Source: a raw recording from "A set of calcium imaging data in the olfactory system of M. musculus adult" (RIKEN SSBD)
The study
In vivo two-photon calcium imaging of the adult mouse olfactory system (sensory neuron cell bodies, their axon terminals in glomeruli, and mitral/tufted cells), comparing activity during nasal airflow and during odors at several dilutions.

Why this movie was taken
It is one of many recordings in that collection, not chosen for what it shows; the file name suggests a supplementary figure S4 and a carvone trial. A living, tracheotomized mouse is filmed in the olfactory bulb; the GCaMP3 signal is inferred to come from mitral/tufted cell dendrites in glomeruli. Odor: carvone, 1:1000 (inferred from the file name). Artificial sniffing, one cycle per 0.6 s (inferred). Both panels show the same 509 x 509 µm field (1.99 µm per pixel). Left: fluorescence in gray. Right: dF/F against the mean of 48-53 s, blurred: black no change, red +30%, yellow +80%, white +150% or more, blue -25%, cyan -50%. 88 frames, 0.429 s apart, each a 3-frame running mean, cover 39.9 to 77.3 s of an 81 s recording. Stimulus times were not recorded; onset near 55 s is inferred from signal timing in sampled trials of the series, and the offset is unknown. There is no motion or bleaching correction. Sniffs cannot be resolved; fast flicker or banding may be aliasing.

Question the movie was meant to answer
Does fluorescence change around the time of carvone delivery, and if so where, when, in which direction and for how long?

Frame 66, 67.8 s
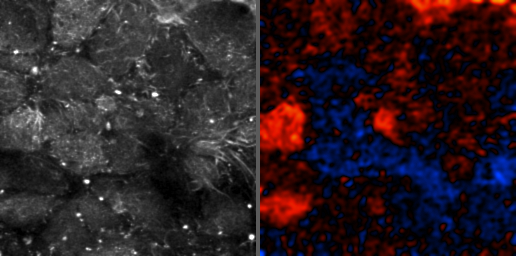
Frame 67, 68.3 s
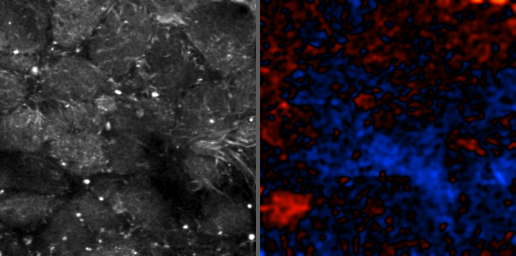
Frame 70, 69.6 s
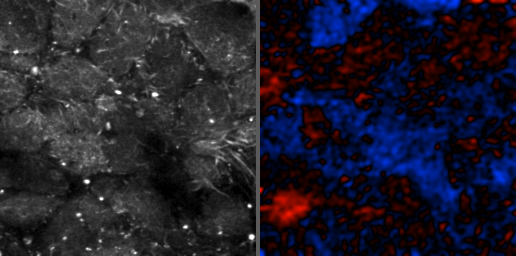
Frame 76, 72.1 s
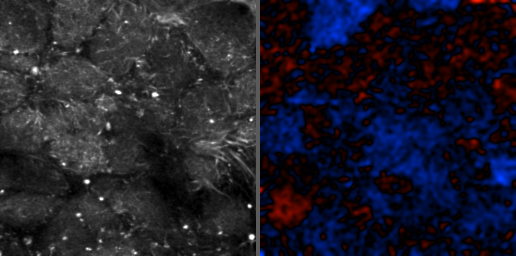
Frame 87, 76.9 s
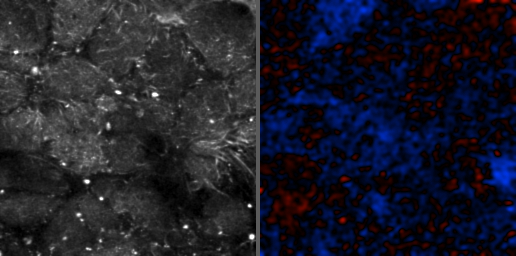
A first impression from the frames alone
One glomerulus keeps its response for about 9 s after stronger responders have collapsed. Seen: the left-edge glomerulus falls from about 60% to within 5% of reference in about 1.3 s. The weaker lower-left glomerulus still holds 15-20% at 68.3-69.6 s, and wanes with fluctuations to 5-10% by 77.3 s. Known: a single indicator with one unbinding rate should not make a weak response outlast a stronger one so greatly. Inference: input probably continues there, from carvone retained at sensitive receptors, prolonged sensory firing or recurrent excitation among sister mitral/tufted tufts. Slow local calcium clearance remains possible.

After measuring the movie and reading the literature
One smell unit stays active after carvone ends
In three of three carvone trials of one field in one mouse's olfactory bulb, nearly all glomeruli switched off within about a second or so of the apparent end of the odor, but one stayed partly active for at least nine seconds; its ripple at the expected sniffing rhythm hints at continued input but does not prove it.

Which part is seen, and which is not: a tail in one glomerulus is seen, in three of three trials of one field. Its cause is untested. Stopping airflow, imaging sensory terminals, a blank trial and receptor block were not available.

When carvone ends, nearly all this field falls silent quickly. The strongest responder, at the left edge, drops from 0.67 to just below its starting level in little more than a second. One weaker glomerulus at the lower left also loses over half of its signal quickly, but the rest wanes with fitted time constants of 11-15 s and is still about 8-11% above reference at the end. The first reader described it correctly.

It is not noise or processing. The territory is the only one of its size above 5% in all three trials, with tail maps correlated at 0.80-0.85; pixels with equal late response have no tail on average. The gray panel agrees, drift is at most 0.3 px, and a brighter neighbour has no tail. The 3-frame mean can smear a signal by under a second, not nine, and it passes only 19% of a 0.66 Hz ripple, so it cannot create one. The excerpt stops at 77.3 s, so the tail's end is not seen; the next trials' pre-odor level is flat.

The tail also ripples at 0.66 Hz, where a 0.6 s sniff would be aliased. In three of three trials the ripple is two to three times its pre-odor size, larger than in any same-length pre-odor window and than filtered noise; motion is far too small. Eight of the eight largest increases among 240 patches, many overlapping, lie on or around this glomerulus.

This suggests input still arriving with each sniff, but three results hold that back. A constant airflow ripple read by a squared indicator predicts the odor ripple within 5%, 1% and 22%. The ripple does not shrink as the tail wanes in two of three trials. And the tail phase lies between the pre-odor and odor phases. I therefore put continued sniff-coupled drive at about 50%, with carvone lingering at a sensitive receptor its simplest form, and slow clearance in part of the glomerulus at about 28%.

The record has no paper text and the source could not be opened. The nearest paper opened, PMC13066794, reports odor information lasting 10-15 s or more in mouse glomeruli, with former responders suppressed; most glomeruli here match that. Outlasting signals in cells and mitral/tufted excitation are also known. What is left as new is one still-excited, rippling glomerulus among suppressed neighbours: a new case of a known kind.

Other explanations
(1) Slow calcium or indicator clearance in a subset of this glomerulus's processes, with an ordinary airflow ripple magnified by a supralinear indicator: about 0.28, raised after a check. For: model predicts odor ripple within 5%, 1% and 22%. Against: needs a fast and a slow pool in the same glomerulus and in no neighbour; not otherwise tested.
(2) Persistent tuft activity not needing sniff input (recurrent, NMDA, intrinsic): about 0.12. Slice depolarisations last about 1.5 s (PMC12044044); in vivo mitral/tufted excitation can outlast sensory input and 4 s sniff intervals (PMC6597857). Against: strong sniff-alias ripple, subject to the caveat above.
(3) Juxtaglomerular cell signal: about 0.06. Can outlast a stimulus by seconds (PMC6175855); the tail fills the neuropil and the GCaMP source is only inferred.
(4) Motion, bleaching, focus, display or averaging artefact: below 0.03. Shift ripple is at most 0.005 px and mask sensitivity at most 0.4% per px, far too small. Matched pixels lack the tail.
(5) Spill from the brighter neighbour at the field edge: below 0.02; its own tail is -0.01 to -0.09.

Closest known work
NEAREST OPENED: PMC13066794 (passages read), two-photon imaging of mouse mitral/tufted glomeruli. Same: odor information persists seconds after odor (10-15 s after 1 s odors, longer with repeats). Differs: it stresses inverted OFF patterns, former responders suppressed, which most glomeruli here match. Left as new: one ON-responder that stays excited, with a sniff-alias ripple, among suppressed neighbours.
PMC6175855 (passages): neuropil follows light closely, many interneuron and few mitral signals outlast it by seconds; cells of one glomerulus, not one glomerulus against others.
PMC6597857 (passages): artificial inhalation; mitral/tufted excitation can outlast sensory input, often beyond 4 s; single-inhalation averages.
PMC4735300 (passages): odor- and receptor-specific prolonged responses, fly.
PMC12044044 (passages): slice depolarisations of about 1.5 s.
PMC4219419 (passages): slow dynamics during 15 s odors, occasional mitral off-responses.
PMC3610170 (passages): glomerular responses as summed sniff responses; apparent offset responses with sniff bursts in awake mice.
PMC7378796 (passages): sniff-locking of sensory input.
PMC4585128 (opened, no matching passage).
PMC3240484 (abstract only): glomerulus-specific burst durations.
Patterson et al. 2013 (odor afterimage): recalled, not found or opened.

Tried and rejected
Rejected as causes: drift, saturation, display scaling, bleaching, neighbour spill and motion ripple. Response size does not predict the tail (r -0.05 to -0.13).
Rejected as evidence: the permutation p values of a check (frames are 3-frame means); frame-by-frame ripple correlation with the left-edge glomerulus (phases differ); single-exponential fit of the left-edge collapse (0.4-2.6 s, unstable).
Not rejected: squared-indicator account of the ripple.
Also against: pre-odor ripple is not zero in the lower-left glomerulus; a small spot near (165,28) also has a tail in one trial (picture), and faint red persists at upper right, below the 5% threshold in the three-trial minimum.

